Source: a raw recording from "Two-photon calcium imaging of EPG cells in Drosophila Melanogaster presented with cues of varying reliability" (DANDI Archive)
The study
The authors image EPG neurons, the head-direction (compass) cells of the Drosophila central complex, while giving walking flies direction cues of varying reliability. They ask how cue reliability shapes the head-direction signal and how cues are combined and learned.

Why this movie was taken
It is one of many recordings in which a closed-loop visual cue, moving with the fly's own turns, changes contrast every 200 s. A head-fixed adult female (fly 7, 60D05/GCaMP7f) walks on a ball. GCaMP7f brightens with calcium, a proxy for activity. The protocerebral bridge, a row of glomeruli in which each half maps the full circle of directions, runs across the frame. Top: fluorescence, mean of 12 planes. Bottom: same view, rise above each pixel's 20th percentile, more smoothed; leftover brain movement also shows. Bright stripe until 19.8 s, then dim stripe to 59.46 s. 183 frames, about 0.33 s apart, each averaging 3 volumes, so fast changes and depth are lost. Motion-corrected in plane; possibly mirrored; no scale. Stripe and fly are not shown. Cumulative heading: 0° at 0 s, 203° at 7.5 s, 364° at 15 s, 416° at 19.5 s, 635° at 30 s, 724° at 45 s, 807° at 58.5 s.

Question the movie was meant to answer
Where is the bridge active over time, how does this relate to the fly's turning, and does it differ between bright and dim stripe?

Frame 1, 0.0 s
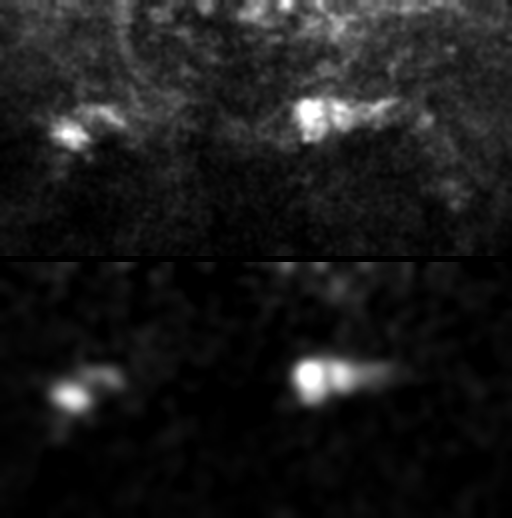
EPG neurons are the fly's compass cells. Their dendrites tile the ellipsoid body ring, and each sends an axon to one glomerulus of the protocerebral bridge, so a single bump of activity on the ring should appear as two bumps here, one per half. In other work, recurrent excitation through PEN and PEG neurons sustains the bump, and Δ7 neurons in the bridge help shape it and suppress activity elsewhere. PEN neurons push it around when the fly turns, while inhibitory ring neurons tie it to visual cues through plastic synapses. Dimming the stripe should weaken that visual tether and leave more of the work to self-motion signals; the test is whether the bump then broadens, weakens or drifts from heading.

With the bright stripe on, the compass holds one clear heading estimate. GCaMP7f signal is concentrated in a lateral group of glomeruli in one half and a group near the midline in the other, with the rest of the bridge nearly silent. Both groups peak at one end and tail off in the same direction along the bridge, as expected of two copies of one bump. The medial copy is brighter, which could reflect expression or sampling as much as activity. One frame sets only the starting position for heading 0°; it cannot show tracking.

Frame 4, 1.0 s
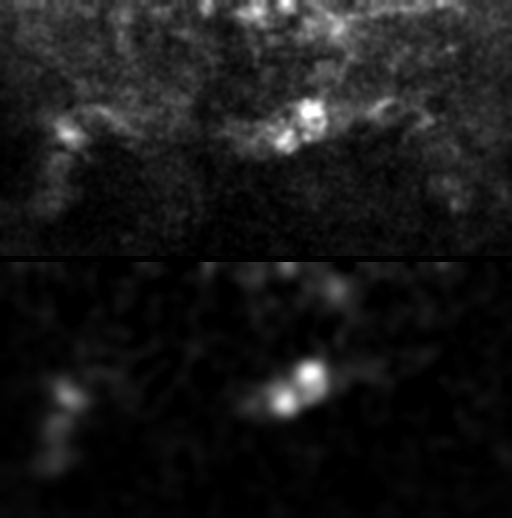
The compass bump has begun to move, and its two copies move together. In the half with the medial copy, EPG axons in the next glomerulus toward the midline brighten step by step as the tail on the lateral side fades, until two neighbouring glomeruli are about equally active. In the other half, signal spreads from the old peak toward the lateral tip, though faintly. Both copies thus shift the same way along the bridge, which supports reading them as one heading estimate and argues against unrelated activity in each half.

The handoff is graded, although GCaMP decay and frame averaging would smooth a faster step. The shift is slightly more than one glomerulus, about 50° if each spans 45°, and the fly has turned 47° by 1.5 s, so the bump follows the turn closely. PEN input probably pushes the bump, but the bright stripe moves with the turn too, so self-motion and visual drive cannot be separated here.

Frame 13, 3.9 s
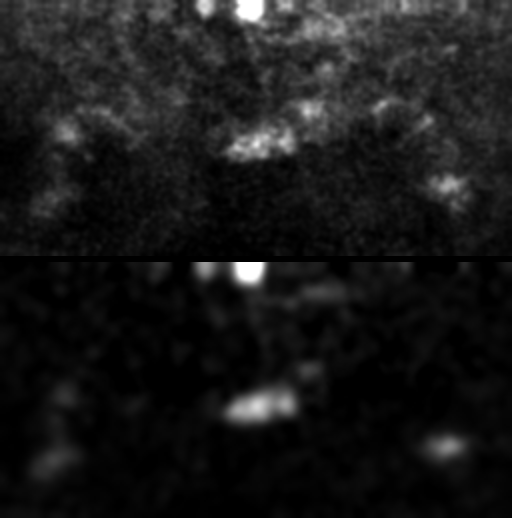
The compass first holds its new position, slipping back slightly, then a fast turn carries the bump around the end of the map. From 1.0 to 2.6 s, EPG activity in both halves edges back toward its starting glomeruli by about 10°, while the fly hardly turns (47° at 1.5 s, 50° at 3.0 s). Between 2.9 and 3.9 s, the old medial peak fades while signal spreads to and across the midline, and the silent lateral tip of that same half lights up. In the other half, the lateral group fades, leaving a weak signal near the tip.

Each half maps a full circle, so activity leaving a half at its midline end should re-enter at its lateral tip. This wrap supports one bump circling the ring. The bump moves about 60°, or one and a third glomeruli, in 1.3 s, as the fly turns from 50° at 3.0 s to 105° at 4.5 s. The round spot brightening above the bridge may be an EPG cell body.

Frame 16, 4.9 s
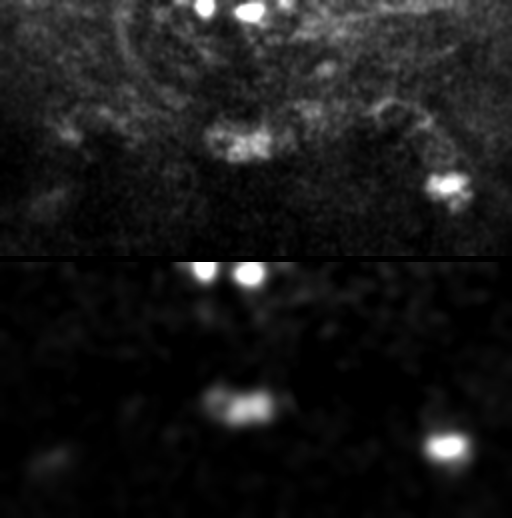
The compass finishes its wrap and then holds a new heading. Most of the change is over by 4.2 s: the EPG terminals at the recently lit lateral tip brighten sharply, and the old medial peak in that half fades to a trace. The midline activity now straddles the midline, about equal in the last glomerulus of each half, while the other half's own lateral group keeps fading. The first half is thus active at both its lateral tip and its midline end, which are neighbours on the ring, and the other copy has moved to the midline end of its half, as expected for a single bump circling the ring.

From 4.2 to 4.9 s the bump barely moves, so the fly has probably slowed or stopped turning. By even counting of glomeruli it sits about 30° ahead of the heading at 4.5 s (105°). Recurrent excitation could hold the bump there, although the bright stripe would also anchor it. The brighter copy remains in the same half despite its new position, which favours a difference between halves in expression or sampling. A second round spot above the bridge brightens with the shift, probably another EPG cell body tuned to this heading.

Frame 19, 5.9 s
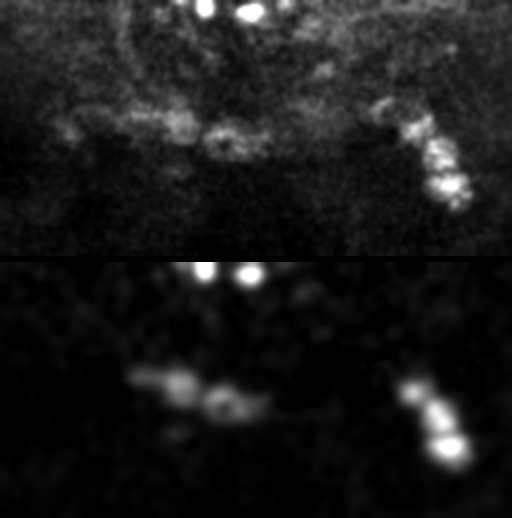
The fly's compass leaves its brief hold and swings on in the same direction as before. EPG axons in the glomerulus next to the recently lit lateral tip brighten faintly at 5.2 s and more by 5.6 s. By 5.9 s that glomerulus is strongly active and the next one toward the midline has joined, while the tip stays bright. In the other half, activity passes from the medial glomeruli toward the lateral side, and its faint lateral-tip remnant disappears. The two copies are still shifting together, as one circling bump should.

The bump's centre moves about 55°, half of it in the last third of a second. The fly turns from 105° at 4.5 s to 186° at 6.0 s, about 54° per second and twice its early average, so the fast shift follows a fast turn. The three-glomerulus width need not mean a less certain heading, because frame averaging and lingering GCaMP signal smear a moving bump. PEN drive probably leads the shift, with the bright stripe reinforcing it. The presumed cell bodies stay bright, so they do not yet confirm tuning.

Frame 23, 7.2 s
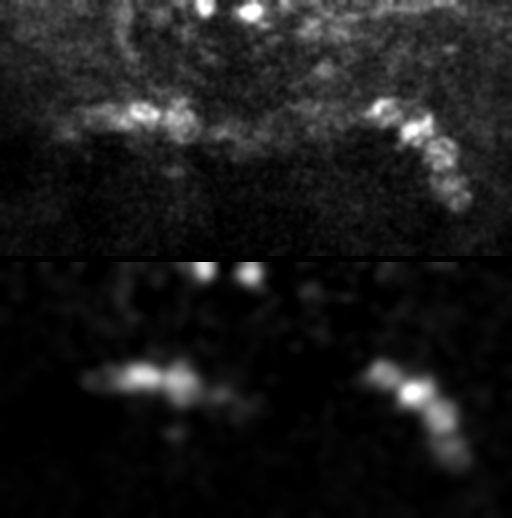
The compass first creeps, then steps forward again, in the same direction as before. From 6.2 to 6.9 s, EPG activity at the lateral tip fades gradually while the third glomerulus inward becomes the peak. By 7.2 s the tip is dim and a fourth glomerulus has joined. In the other half, the glomeruli nearest the midline fade and the peak moves laterally. The trailing glomeruli fade as the leading ones brighten, so this is a moving bump rather than a widening one; slow GCaMP decay probably leaves the long tail.

By rough count the bump has travelled about five glomeruli since the start, 220–240°, against the fly's 203° at 7.5 s. The bump therefore tracks the turn but runs slightly ahead. This cannot separate PEN-driven updating from visual anchoring.

Relative to each glomerulus's resting fluorescence, the two copies are about equally active, which weakens the case for a real difference in activity between halves. The presumed cell bodies dim slightly, weak support for heading tuning.

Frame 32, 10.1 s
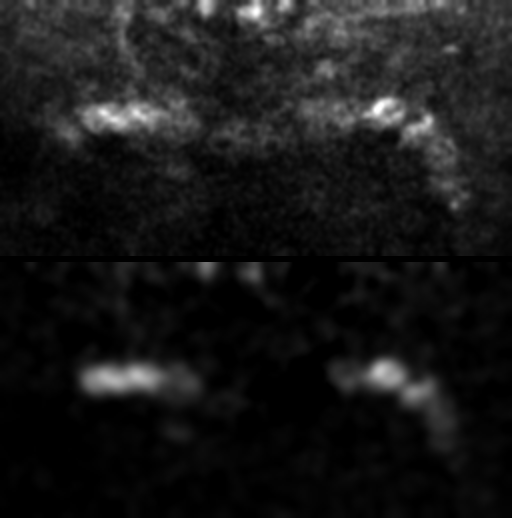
The compass slips back briefly, then moves forward again to a new heading. By 7.8 s, EPG axons in the second glomerulus and at the lateral tip rebrighten while the fourth dims; in the other half, faint signal returns toward the midline. Renewed brightening of trailing glomeruli cannot be slow GCaMP decay, so the bump really backed up, by a little under half a glomerulus. The fly's heading still rises over this time, from 203° at 7.5 s to 235° at 9.0 s, so the slip may undo an overshoot of the bump, or reflect a counter-turn too short for the heading samples. The bump lingers until about 8.8 s, then advances gradually. By 10.1 s the fourth glomerulus is the peak and a fifth faintly active, while the other copy has moved laterally. The net gain is a little under one glomerulus, roughly 35–40°.

The bump's peak weakens by about a quarter between 8.2 and 9.1 s, although it stays as narrow as before. In other work EPG amplitude, but not width, varies with turning speed [PMC5440168]; the fly turns at 17–21° per second here, so slower turning or walking is one possibility. The presumed cell bodies stay bright through the slip and fade as the bump leaves, stronger support for heading tuning.

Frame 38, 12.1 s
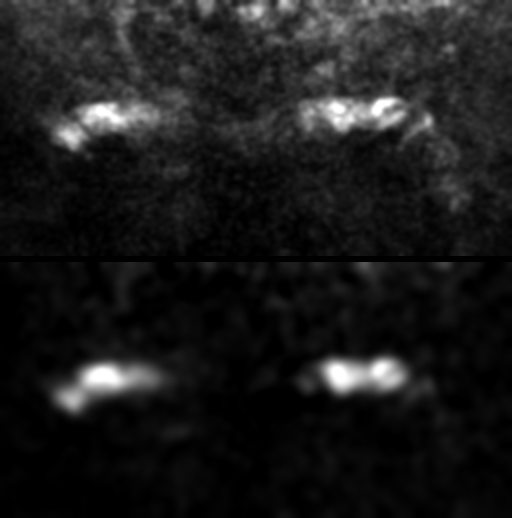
The compass advances in two steps with a pause between them, still in the forward direction, and its activity strengthens. From 10.1 to 10.8 s, EPG axons in the fifth glomerulus from the lateral tip brighten as the trailing tail fades. Until 11.4 s the bump holds. By 12.1 s the fifth matches or exceeds the fourth, while the other copy reaches the third glomerulus from its own lateral tip.

The net shift is just under one glomerulus, about 40°. By even counting the bump has now travelled about 315° since the start, and the fly's heading is 312° at 12.0 s, so the two agree closely. Both copies are approaching their starting glomeruli.

The fourth glomerulus brightens even as the bump's centre moves past it, so uneven expression cannot explain the gain. The fly's turning speeds up from about 17 to 35° per second, which probably raises EPG drive. The more compact copy need not mean a surer heading, because its earlier tail may have been decaying GCaMP signal.

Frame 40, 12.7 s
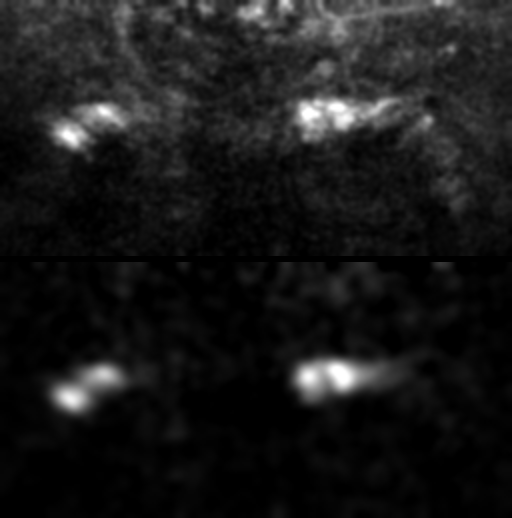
The compass takes a quick forward step, in the same direction as before. By 12.4 s, EPG axons in the fourth glomerulus from the lateral tip dim while a sixth, closer to the midline, appears. By 12.7 s the sixth nearly matches the fifth and the fourth is only a faint tail. In the other half, the third glomerulus from the lateral tip overtakes its inner neighbour and the tail disappears. The linked shift again supports one bump.

The centre moves about two-thirds of a glomerulus, roughly 30°, in under 0.7 s, faster than the 29° per second the fly averages from 12.0 to 13.5 s, so the fly is probably in a brief turn. Both copies now lie close to their starting glomeruli, consistent with a heading nearing a full circle.

The fourth glomerulus loses most of its signal in about 0.6 s. My earlier notes therefore probably overstated slow GCaMP decay: tails lasting longer more likely include continuing EPG activity.

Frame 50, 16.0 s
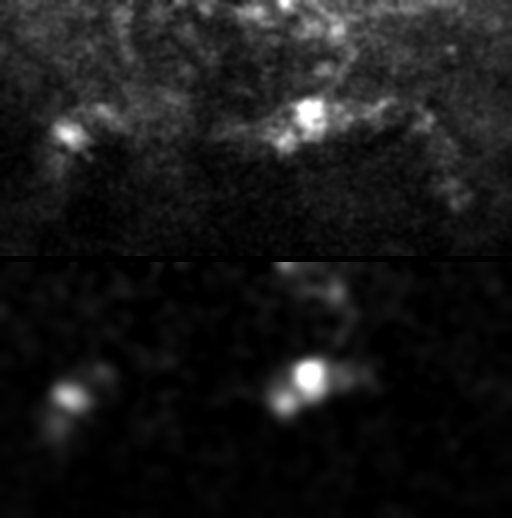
The compass completes its lap and edges past its starting point, more slowly than before. By 13.7 s, EPG axons in the sixth glomerulus become the clear peak as the fifth fades. The bump then nearly holds, with a slight slip back at 15.4 s. By 16.0 s the next glomerulus toward the midline lights up and the fifth is a faint tail. In the other half, the inner neighbour fades and weak signal appears farther out.

The net shift is about one glomerulus. At 15 s, with heading at 364°, both copies peak about where they began, within about 10° of the position heading predicts. With the bright stripe, the heading-to-bump offset is therefore preserved over a full turn. Visual input may correct errors in PEN-driven updating, but the movie cannot show which input keeps the offset.

A spot above the bridge and a thin process descending from it brighten, plausibly an EPG cell body and neurite, again supporting heading tuning.

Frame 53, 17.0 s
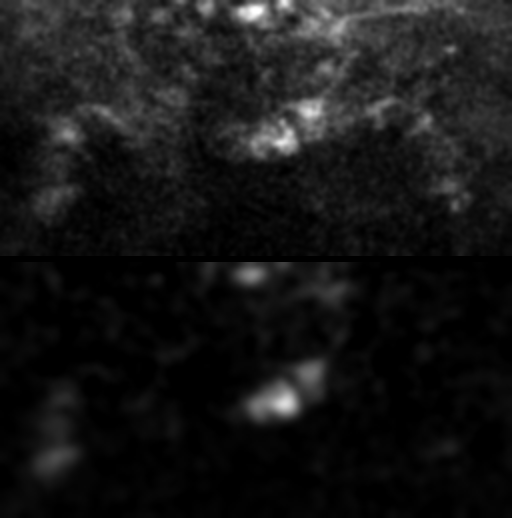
The compass takes another forward step past its starting heading. In the half with the medial copy, EPG axons in the sixth glomerulus dim steadily after 16.3 s while the seventh, nearer the midline, strengthens. The two are about equal at 16.7 s, and by 17.0 s the seventh leads, with weaker signal beyond it. In the other half, the old peak fades and activity reaches the lateral tip, so the two copies still move together. Faint signal at the first half's own lateral tip is too weak and brief to count as a wrap.

The shift is about 40° in a second, leaving the bump ahead of the heading of 395° at 16.5 s. Heading gains only 52° from 15 to 19.5 s, so good tracking predicts a slower phase or a reversal before 19.5 s.

Both copies look dimmer than at 16.0 s, but mostly because they now occupy glomeruli that are always dim. The outer glomeruli of the lateral copy rest at about a fifth of the fluorescence of their inner neighbour, and activity relative to rest has hardly changed. Uneven expression or depth sampling therefore explains the apparent loss better than weaker drive. The spot above the bridge that brightened near this bump position at 3.9 s brightens again, which supports an EPG cell body tuned to this heading.

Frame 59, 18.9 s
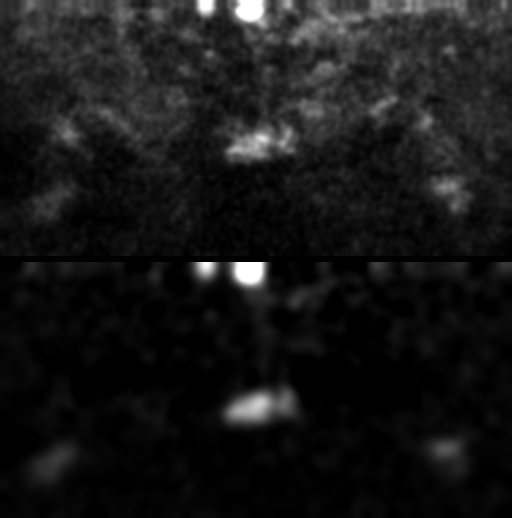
The compass hesitates, then carries its bump to the end of the map and begins to wrap, as at 3.9 s. Until 17.6 s, EPG axons in the sixth glomerulus fade as the bump edges on. At 18.0 s they rebrighten, as does the inner glomerulus of the lateral copy, so both copies slip back together. The faster forward step comes by 18.6 s: the sixth falls nearly silent, activity spreads to and across the midline, and the same half's lateral tip lights up. By 18.9 s the seventh is fading and the other half's lateral signal is weak.

The bump now sits about two glomeruli past its 15 s position, roughly 100°, against a heading gain of 44° by 18.0 s and 52° by 19.5 s. Even the bright stripe therefore does not stop the bump running one glomerulus ahead for a moment. The fly may have turned and turned back between heading samples, or the bump may have overshot. The brief reversal partly bears out the 17.0 s prediction.

The presumed cell bodies brighten strongly as the bump approaches the tip. One is near the display limit, so a dimming during the slip could be missed.

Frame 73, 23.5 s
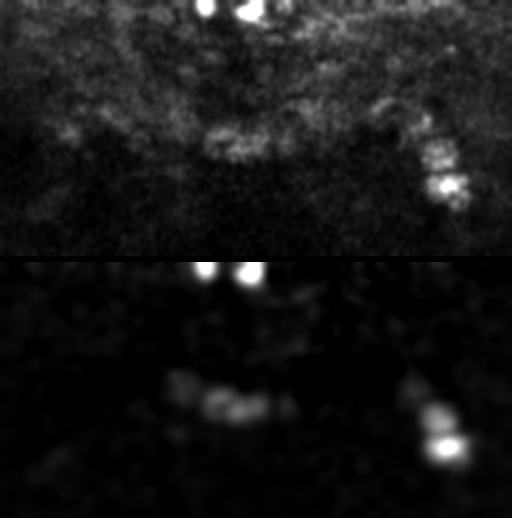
The compass slips back, holds as the stripe dims, then completes its wrap around the map. By 19.6 s, just before dimming, EPG axons in the sixth glomerulus rebrighten while that half's lateral tip fades. The bump then sits about one and a half to two glomeruli past its start, roughly 80°, still some 25–30° beyond the 56° expected from heading. The large shift at 18.9 s was thus partly transient.

From 19.6 to 21.2 s the bump wavers by about 15° either way with almost no net movement, and shows no clear change in width or strength across the dimming. By 21.0 s it matches the fly's 437°. Recurrent excitation could maintain it, but the dim stripe is still a cue. By 21.9 s a fast step silences the sixth and strongly lights the tip; after a slight slip back at 22.9 s, the second glomerulus joins by 23.5 s and the other copy moves laterally.

The net advance after 19.6 s is about two glomeruli, roughly 85°, close to the fly's own turn of about 100° from 19.5 to 23.5 s. PEN drive may contribute more now, but continued visual anchoring is equally possible.

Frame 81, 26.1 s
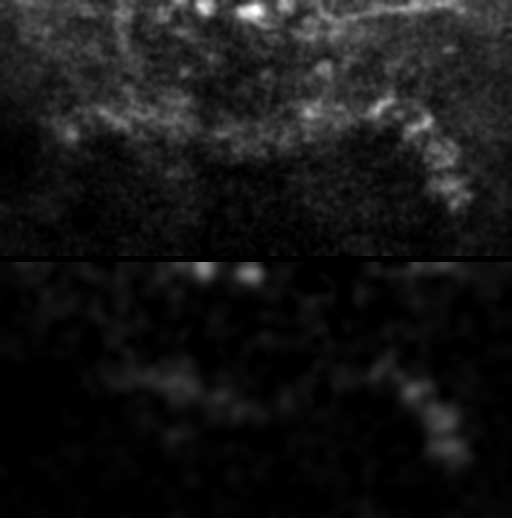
The compass edges forward, then its bump weakens sharply almost in place. By 23.8 s, EPG axons in the third glomerulus from the lateral tip join the second and the tip; by 24.5 s the second and the tip are equally active with the third close behind, while the other copy also moves laterally. The net shift is about one glomerulus, with a slight slip back toward the tip at 25.2 s.

The peak fades steadily after about 24 s, and by 26.1 s both copies have fallen to roughly a third of their bright-stripe strength and the two brightest presumed cell bodies have dimmed, yet no other glomeruli take over strongly. EPG activity has therefore dropped overall rather than relocated; the bridge's resting outline stays visible, which argues against simple loss of focus. The remaining activity is also spread over more glomeruli than at any time under the bright stripe, although faint background counts for more when the bump is weak.

A weaker, broader bump is what poorer visual drive might produce, but it comes more than 4 s after dimming. The fly's turning slows and reverses, from 540° at 24.0 s to 573° at 25.5 s and back to 556° at 27.0 s, so reduced movement drive is equally plausible. The decline is far deeper than the one at 8.2 s under the bright stripe, when the bump stayed narrow.

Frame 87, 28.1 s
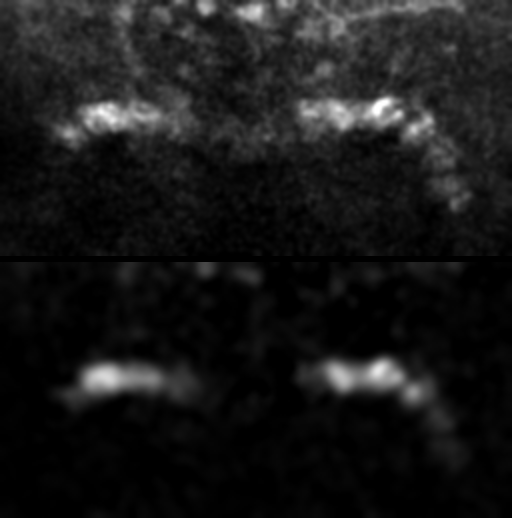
The compass recovers from its lull, and the bump re-forms farther along the map. Until 26.8 s it stays weak and almost still. At 27.1–27.4 s, EPG axons in the fourth to sixth glomeruli from the lateral tip become faintly active before the trailing ones fade, so the activity is briefly very broad. By 28.1 s it has gathered strongly in the fourth and fifth, with the tip nearly silent, while the other copy has moved laterally and brightened.

The shift is about two glomeruli, roughly 85°, mostly within a second, as the fly turns from 556° at 27.0 s to 650° at 28.5 s, its fastest turn so far at 63° per second. In other work EPG amplitude rises with turning speed [PMC5440168], so increased PEN drive could both push and strengthen the bump; recurrent excitation and inhibition probably sharpen it. The brief breadth may be partly smearing.

The bump now lies within about 40° of the position heading predicts. Strong activity under the dim stripe shows that the 26.1 s weakening was not a lasting effect of dimming, and its return with a fast turn favours a movement-related cause. The presumed cell bodies dim as the bump leaves, again supporting heading tuning.

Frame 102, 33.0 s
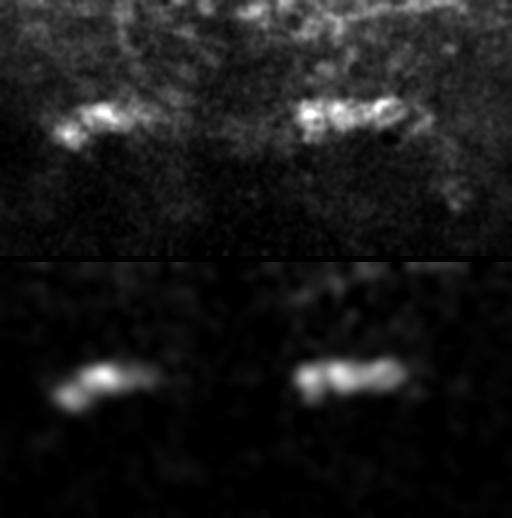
The compass now holds its heading while the fly turns back and forth beneath it. Until 30.7 s, EPG axons in the fourth and fifth glomeruli from the lateral tip stay dominant, the third has faded and the sixth slowly joins. By 31.4 s the sixth dims and the third rebrightens, and the other copy also shifts back medially, so the bump slips back, but only by about 10°. The largest step falls between 32.0 and 33.0 s: the sixth brightens, the fourth weakens and the third falls nearly silent, while the other copy shifts laterally.

The fly's heading falls from 650° at 28.5 s to 596° at 31.5 s and returns to 649° at 33.0 s. The bump barely follows this 54° reversal, so it leads the heading by about 35° at 30.0 s, about 65° at 31.5 s and about 40° at 33.0 s. No lead of this size lasted under the bright stripe. A weaker visual tether, with PEN drive under-counting the backward turn, could explain it, although heading is sampled only every 1.5 s. Activity stays strong in two to three glomeruli, no broader than during some bright-stripe turns, so a compact bump can still be displaced from heading.

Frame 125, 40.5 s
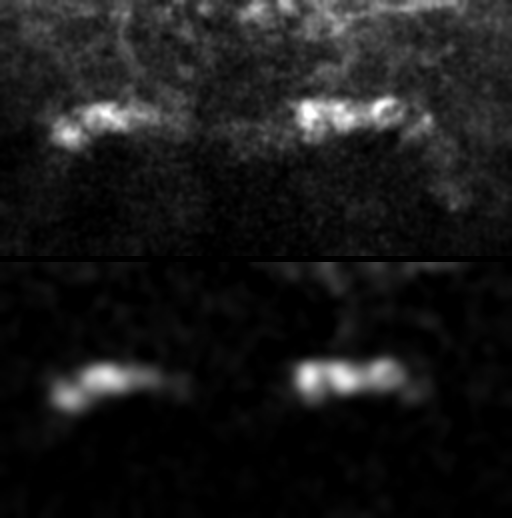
The compass now swings back and forth, with almost no net advance. EPG activity slips back at 33.7 s, moves forward at 35.6 s, back at 36.6 s and forward at 37.9 s, with the sixth glomerulus from the lateral tip as the peak at both forward extremes. The largest reversal follows: by 39.2 s the fourth dominates and the third is faintly active, before the fifth and sixth recover by 40.5 s. The other copy swings the same way each time, so the bump itself moves.

Most swings span just under a glomerulus, about 35–40°, and the largest is about 55°. That one matches a real turn: the fly's heading drops from 663° at 37.5 s to 624° at 39.0 s and returns to 665° at 40.5 s, so PEN drive or the dim stripe still moves the compass. The earlier swings come while sampled heading stays within 647–663°, so they may be turns too brief for the samples or wandering of the estimate. The bump leads heading by about 20–60° throughout. Its peak drops to about 70% of bright-stripe strength from 34 to 38 s, then recovers. Good tracking predicts a peak near the sixth glomerulus by 45 s.

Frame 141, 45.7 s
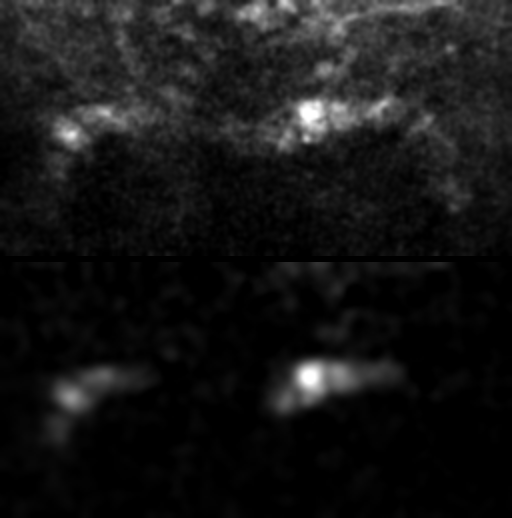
The compass makes one more full swing, then a forward turn brings it back to its starting heading. The EPG bump edges forward by 41.5 s, wavers, and is forward again at 42.8 s with the sixth glomerulus from the lateral tip as the peak. By 43.8 s it has slipped back nearly a glomerulus: the fourth leads, the third is faintly active and the sixth has faded. It then advances quickly; by 44.8 s the sixth is the clear peak and the seventh joins, while the other copy peaks in the third glomerulus from its lateral tip with weaker signal farther out. The fourth fades further by 45.7 s, leaving a net shift of about one glomerulus.

The fly does the same: 684° at 42.0 s, back to 638° at 43.5 s, then on to 724° at 45.0 s. The bump copies the direction of both turns, though it falls back less than the fly. This bears out my prediction: at 724°, two laps, the peak is again near the sixth, as at 15 s. The offset, which had reached about 65° at 31.5 s, is back to nearly zero. The dim cue may have pulled the bump back into register, or errors of opposite sign may have cancelled.

The medial copy is again the brighter, as at 0 s. Its advantage may depend on which glomeruli are active, through expression or sampling, rather than on the whole half.

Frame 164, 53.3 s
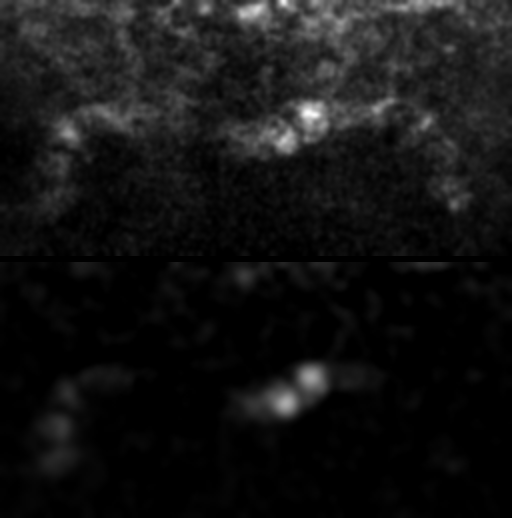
The compass wavers around its starting heading for about six seconds, then steps forward. By 47.0 s the EPG peak in the sixth glomerulus from the lateral tip dims while the fourth and fifth strengthen. By 48.4 s both copies are weak, at about half their bright-stripe strength, and the medial one is spread over three near-equal glomeruli. At 49.0 s this weak, broad bump slips back by most of a glomerulus, although the fly's heading does not (730° at 48.0 s, 741° at 49.5 s), leaving it about 40° behind. The sixth recovers by 49.7 s, the seventh strengthens at 50.6 s, and the fifth rebrightens at 51.9 s. By 53.3 s the fifth is nearly silent and the seventh matches the sixth, while the other copy moves farther laterally.

The net advance is about one glomerulus, while heading gains only about 20°, so the bump leads by roughly 25° at 52.5 s. Even at 49.7 s the bump remains weaker than at any time under the bright stripe, and broad, so low strength and breadth go together here. Weaker visual anchoring would fit a weak, broad bump that drifts from heading, as would back-and-forth turns smeared by averaging. Good tracking of 807° predicts a wrap by 58.5 s.

